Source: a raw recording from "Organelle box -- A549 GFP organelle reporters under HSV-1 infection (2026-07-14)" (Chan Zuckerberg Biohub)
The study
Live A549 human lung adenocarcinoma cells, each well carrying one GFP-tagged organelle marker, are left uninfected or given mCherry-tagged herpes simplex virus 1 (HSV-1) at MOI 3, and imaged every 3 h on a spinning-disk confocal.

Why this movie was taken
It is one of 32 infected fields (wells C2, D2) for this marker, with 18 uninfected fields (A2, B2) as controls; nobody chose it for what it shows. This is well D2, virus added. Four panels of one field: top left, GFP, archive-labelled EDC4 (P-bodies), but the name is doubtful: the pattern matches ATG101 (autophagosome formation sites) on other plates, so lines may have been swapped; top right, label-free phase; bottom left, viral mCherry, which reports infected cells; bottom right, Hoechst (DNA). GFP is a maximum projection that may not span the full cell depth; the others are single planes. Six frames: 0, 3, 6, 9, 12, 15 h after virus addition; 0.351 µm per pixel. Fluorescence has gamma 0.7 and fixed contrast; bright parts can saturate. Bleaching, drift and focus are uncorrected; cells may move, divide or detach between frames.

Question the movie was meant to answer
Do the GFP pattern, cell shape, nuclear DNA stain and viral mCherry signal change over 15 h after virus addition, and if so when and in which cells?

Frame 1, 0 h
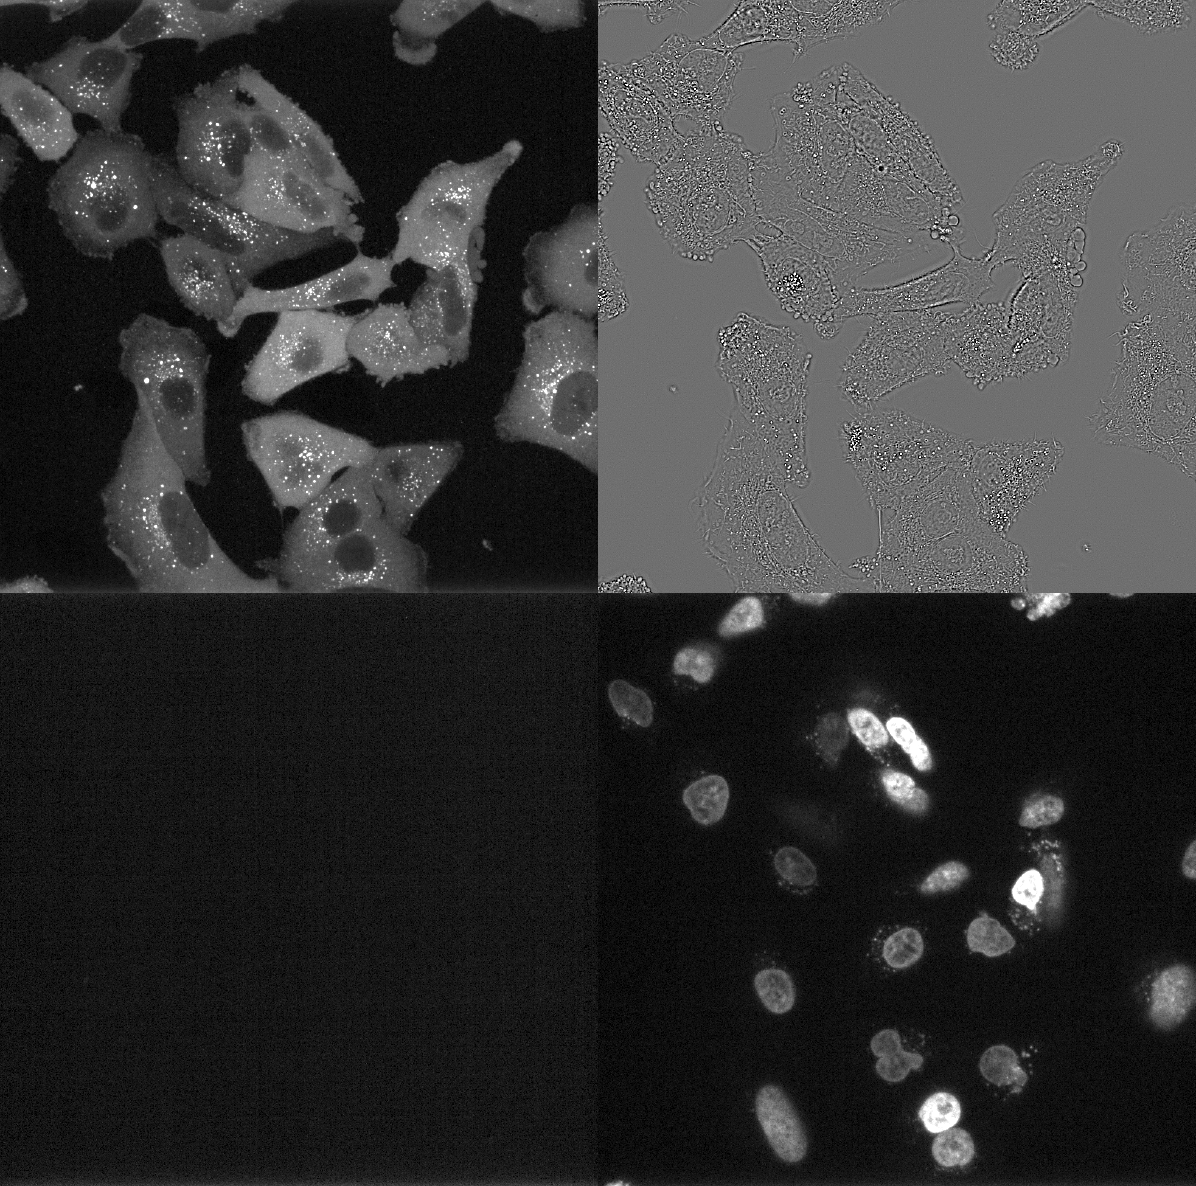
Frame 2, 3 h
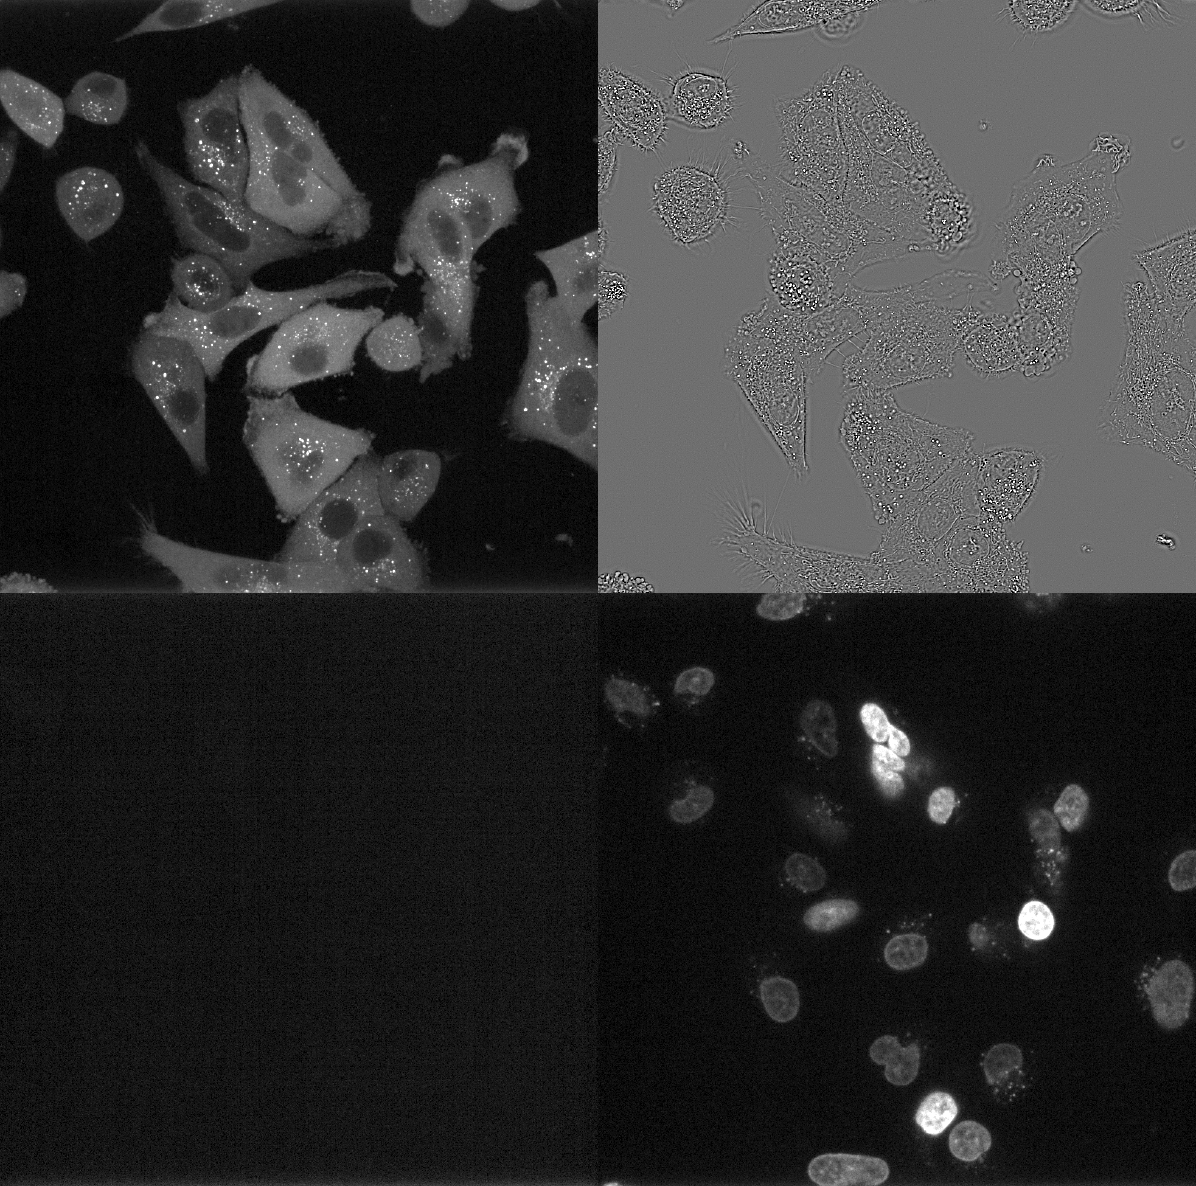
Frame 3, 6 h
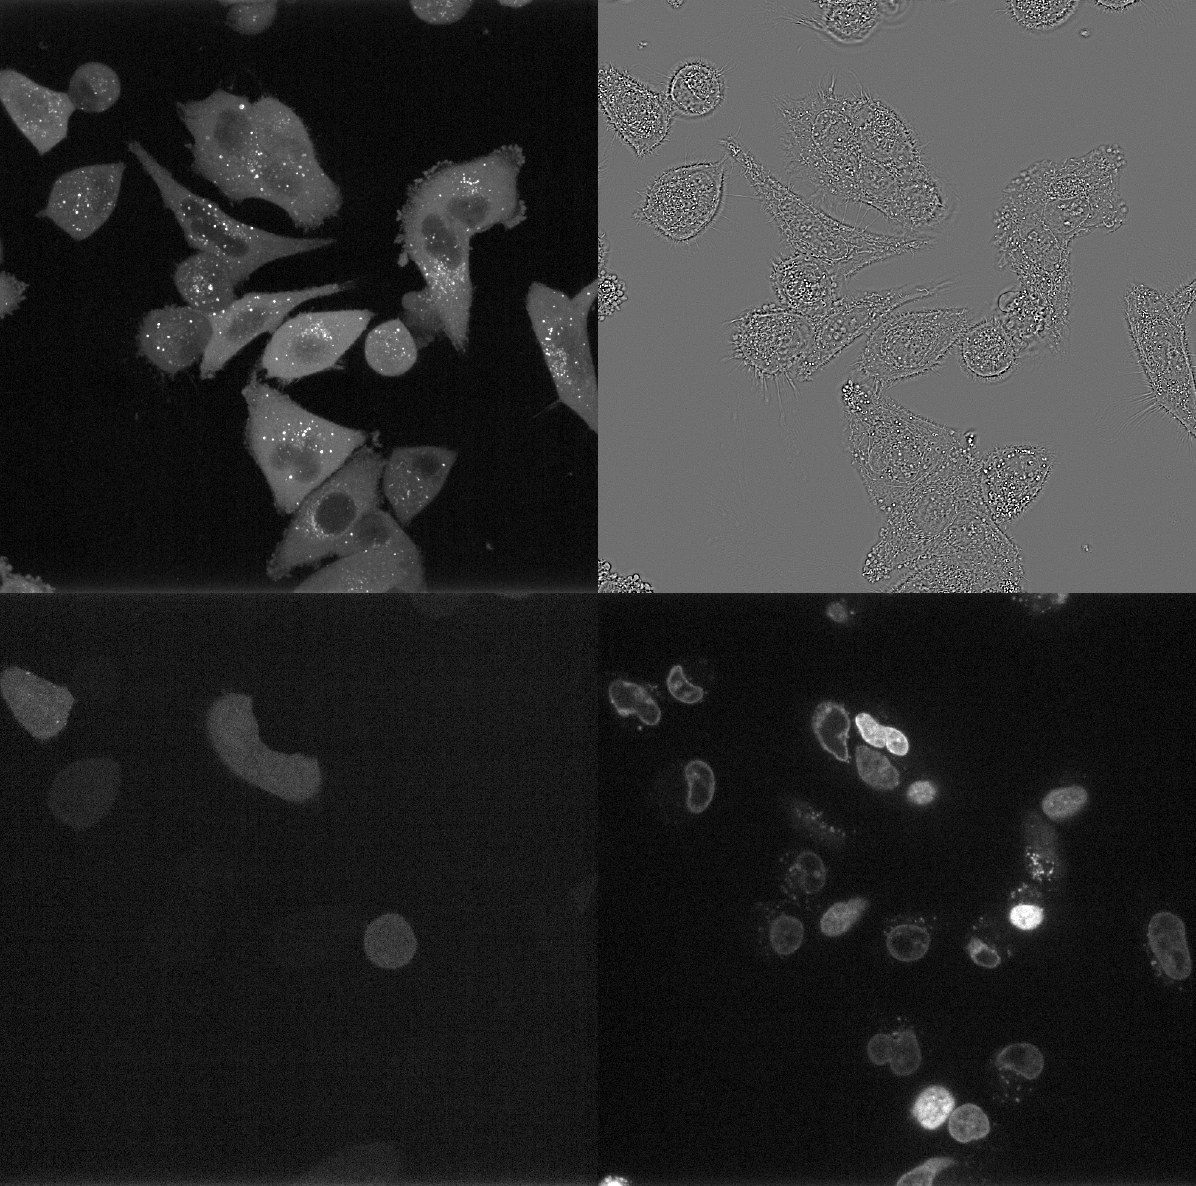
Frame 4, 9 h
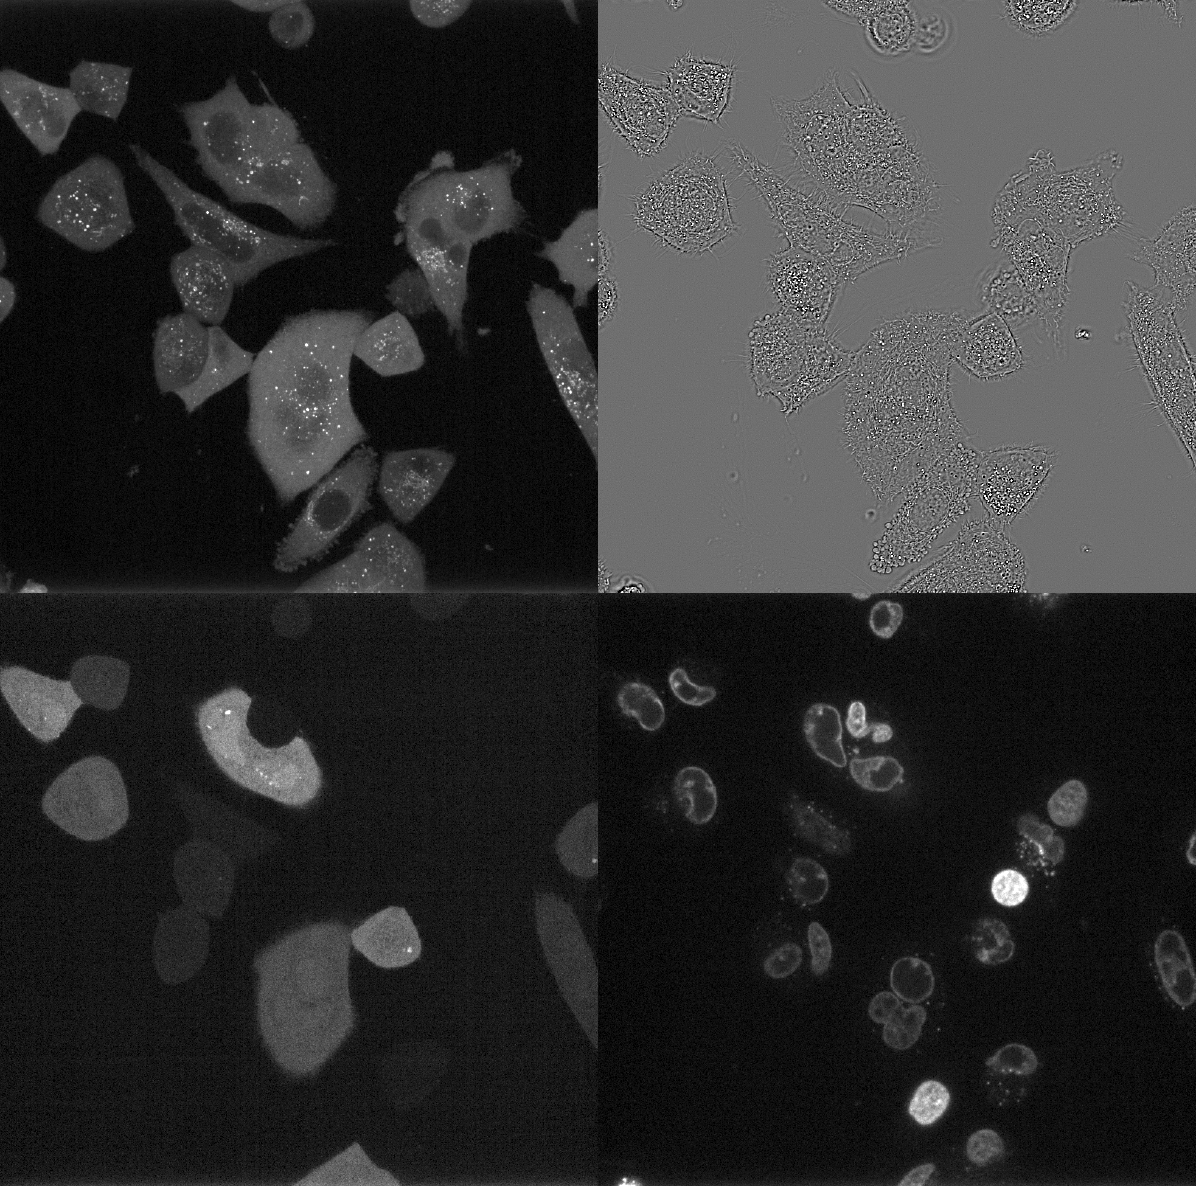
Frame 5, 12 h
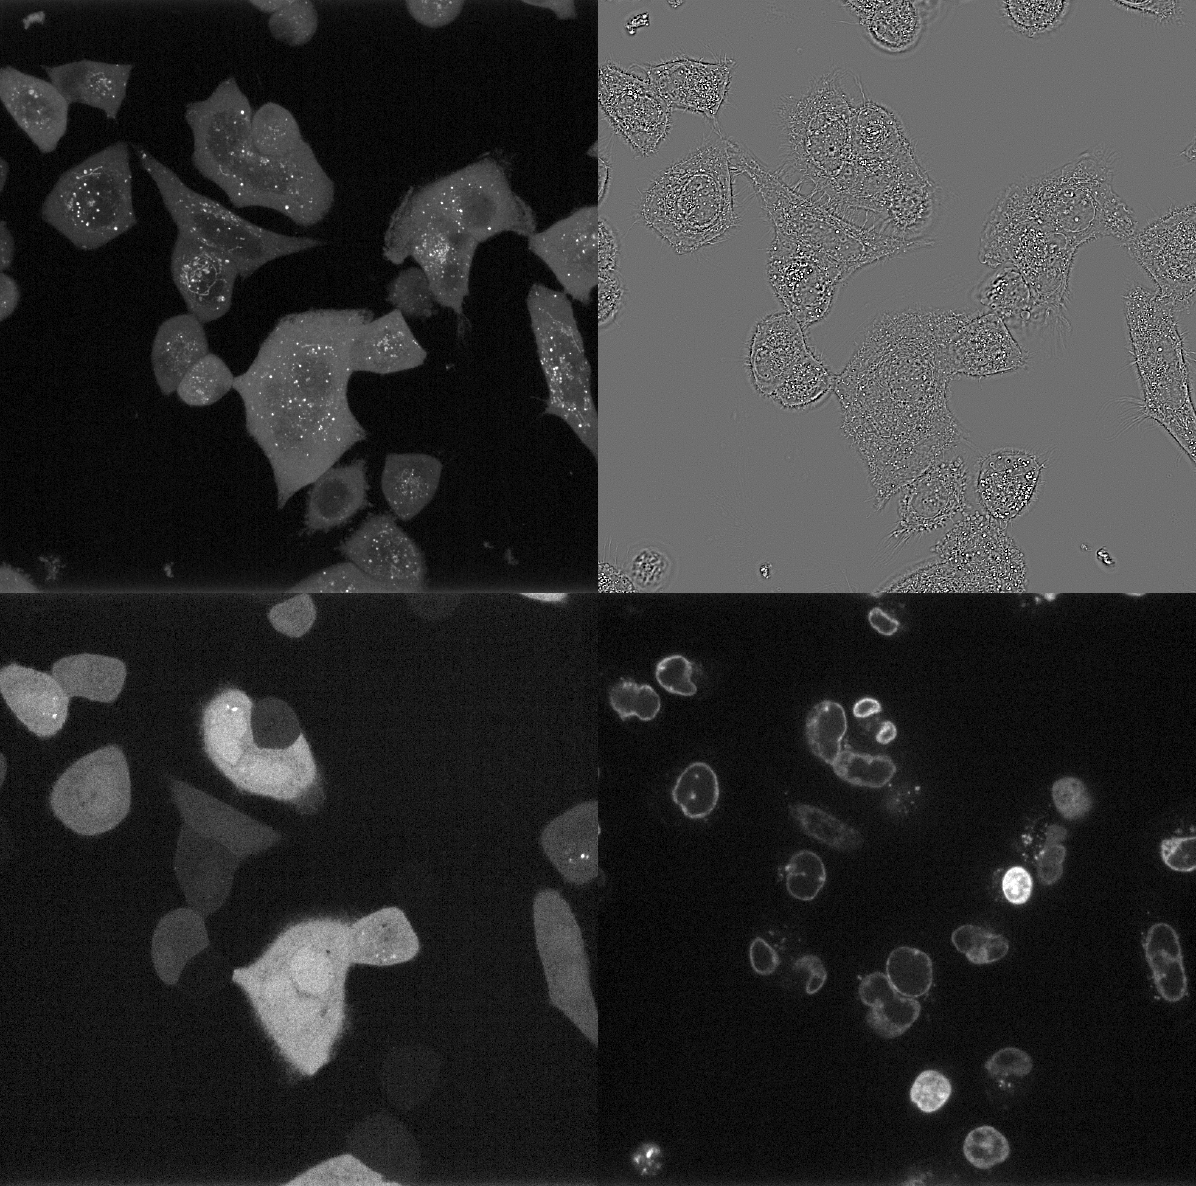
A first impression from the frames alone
Cells with the brightest Hoechst at the start are the ones that stay virus-negative or turn positive late. Frames: the brightest compact nucleus of the right-hand group and the bright nucleus of the lower small cell remain filled, in cells without clear mCherry at 15 h. The two very bright upper nuclei lie in a cell that is negative at 9 h and only weakly positive from 12 h. Most strongly positive cells began with dim or moderate Hoechst. Established: Hoechst signal depends on DNA content, compaction and dye uptake or efflux, and minor-groove dyes can disturb replication and transcription. Inference: cell-cycle or chromatin state may limit HSV-1 expression, or a high dye load may itself suppress the virus, which would be an assay artefact. The sample is small, and the crescent's second nucleus, from the same bright cluster, may be a counterexample.

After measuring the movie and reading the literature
DNA-dye-bright cells tend to express virus later
In four films of virus-treated lung cancer cells, the nuclei dimmest in DNA dye at the start all made the virus's red marker by 15 h (24 of 24), while 9 of the 25 brightest did not; this is a tendency with many exceptions, and whether the dye, the cell's state or something else causes it was not tested.

No test here can say why, and the strong wording fails: of nine nuclei with the highest Hoechst at 0 h in four infected fields, five stayed without viral mCherry at 15 h but four became positive, two by 6 h. In the main movie alone the relation is not significant (19 nuclei, r = -0.25, p = 0.31).

The named cells are as described. The right-hand and lower bright nuclei stay negative, and the upper bright pair is negative at 9 h and weak from 12 h. The third nucleus of that cluster, by eye, became the crescent's early, strong lower nucleus. Moderate and dim nuclei can be negative too.

What survives is a graded tendency. Across 96 tracked of 122 starting nuclei, in two wells of one plate, brighter Hoechst goes with less mCherry at 15 h (pooled r = -0.35, p = 0.0008) and later onset (r = 0.41). In the dimmest quarter 0 of 24 were negative; in the brightest, 9 of 25. By 9 h, 20 of 24 against 7 of 25 were positive. Merged into putative cells, negatives are 1 of 20 against 9 of 21. Several measurements weaken it: well D2 alone gives p = 0.059, dropping saturated nuclei leaves -0.26, mCherry read outside the nucleus gives -0.26, and among cells that turned positive Hoechst does not predict brightness (p = 0.18), only onset (p = 0.019). Automatic tracks and adjustment for focus, size, density and GFP leave it unchanged.

Hoechst and mCherry are single planes, not projections; focus was checked, cell height and missing nuclei were not. Nuclei in infected wells dim by 6 h while controls do not, in later-negative cells too, so the stronger 3 h association (-0.47) may include infection or a medium change.

My inference, about even odds, is that brightness marks a pre-existing cell state. In two uninfected fields brightness rank persists for 3 h, and A549 cells are known to differ in dye efflux. Cell cycle is a published predictor (Drayman 2017), though another study including A549 found little dependence. Dye suppression of the virus is made less likely, not excluded, by a report that 20 or 200 nM Hoechst spared an HSV-1 reporter; the dose here is unrecorded.

The nearest paper is Drayman 2017. What is left as new is the correlation between live Hoechst brightness and reporter onset, not found in eight title-and-abstract searches. Regressing the 28 unseen infected fields, and adding dye only at the end, are the needed tests.

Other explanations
1. Dye load suppresses virus or reporter, about 15%. FOR: graded relation; Hoechst dyes block poxvirus (PMC5571260). AGAINST: same paper, 20 or 200 nM Hoechst 33342 did not significantly change HSV-1 GFP in HeLa. Dose here unrecorded; untested.
2. Cell cycle/DNA content, about 15%. FOR: Drayman found late-cycle cells less likely to start expression. AGAINST: nuclear area unrelated (r = -0.05), integrated Hoechst no better than mean (both -0.35). PMC10374626 reports variability independent of cell cycle, with G1 cells, not G2, less infected.
3. Optical, projection or tracking artefact, about 10%. Hoechst and mCherry are single planes, not projections, so focus and cell height could affect both; the measured area is small. AGAINST: survives sharpness adjustment and the sharper half (-0.40), automatic tracks, removal of saturated and eye-corrected tracks. But the ring measure is weaker (-0.26), so part may come from nuclear measurement. Untracked 26 nuclei, hidden fusion and division not excluded.
4. Infection already dims Hoechst, about 5% for the 0 h relation. FOR: infected-well nuclei fall to 0.52-0.69 of 0 h by 6 h, controls rise to 1.20 and 1.56. AGAINST: relation present at 0 h; later-negative nuclei also fall (0.69). It probably contributes to the stronger 3 h value.
5. Chance or clustering within two wells, about 5%: nuclei in one cell and neighbours are not independent, so p values are optimistic; merging cells leaves r = -0.38.

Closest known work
Nearest: PMC5676043 (opened at search terms), Drayman 2017. Same: live single cells, state at infection predicts start of HSV-1 gene expression (cell cycle, velocity, density; 59% correct). Differs: cell cycle inferred from image features and tagged proteins; in the passages read, no Hoechst brightness. What is left as new is only the correlation of live Hoechst brightness at 0 h with mCherry onset in A549.
PMC10374626 (opened at terms), Pietila 2023: includes A549, fixed imaging; heterogeneity independent of cell cycle and size, no preferred preexisting state among its markers. In tension.
PMC5571260 (opened at terms): Hoechst blocks poxvirus; 20/200 nM spares HSV-1 reporter; no per-cell dye load.
PMC5113006 (opened at terms): A549 Hoechst staining varies with ABCG2 and DNA content; no virus.
PMC6570482 (opened at terms): HSV-1 single-cell heterogeneity; the one Hoechst passage is a stain after antibody labelling.
PMC5750403, PMC5962532, PMC11468280: search openings only.
Eight searches of titles and abstracts found no paper making this link; full texts were not searched.

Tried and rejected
'Brightest stay negative or late' as a rule: rejected (4/9 positive, 2 by 6 h). 'Bright cells, once positive, are weaker': not supported (r = -0.16, p = 0.18, n 75). Nuclear area (-0.05), GFP level (0.05): no relation. Neighbours +0.19, sharpness +0.11: weak, adjusting does not remove the effect. Hoechst change 0-3 h: sign inconsistent, +0.19 in C_2_13 (pooled -0.22). mCherry threshold 0.01-0.1: bright negatives 5-6/9 v 13-30/87; at 0.1 the contrast is smaller. Automatic link of main #9 to the compact nucleus near the crescent was replaced by eye (two-lobed shape), which goes against the claim; dropping #9 gives -0.36.

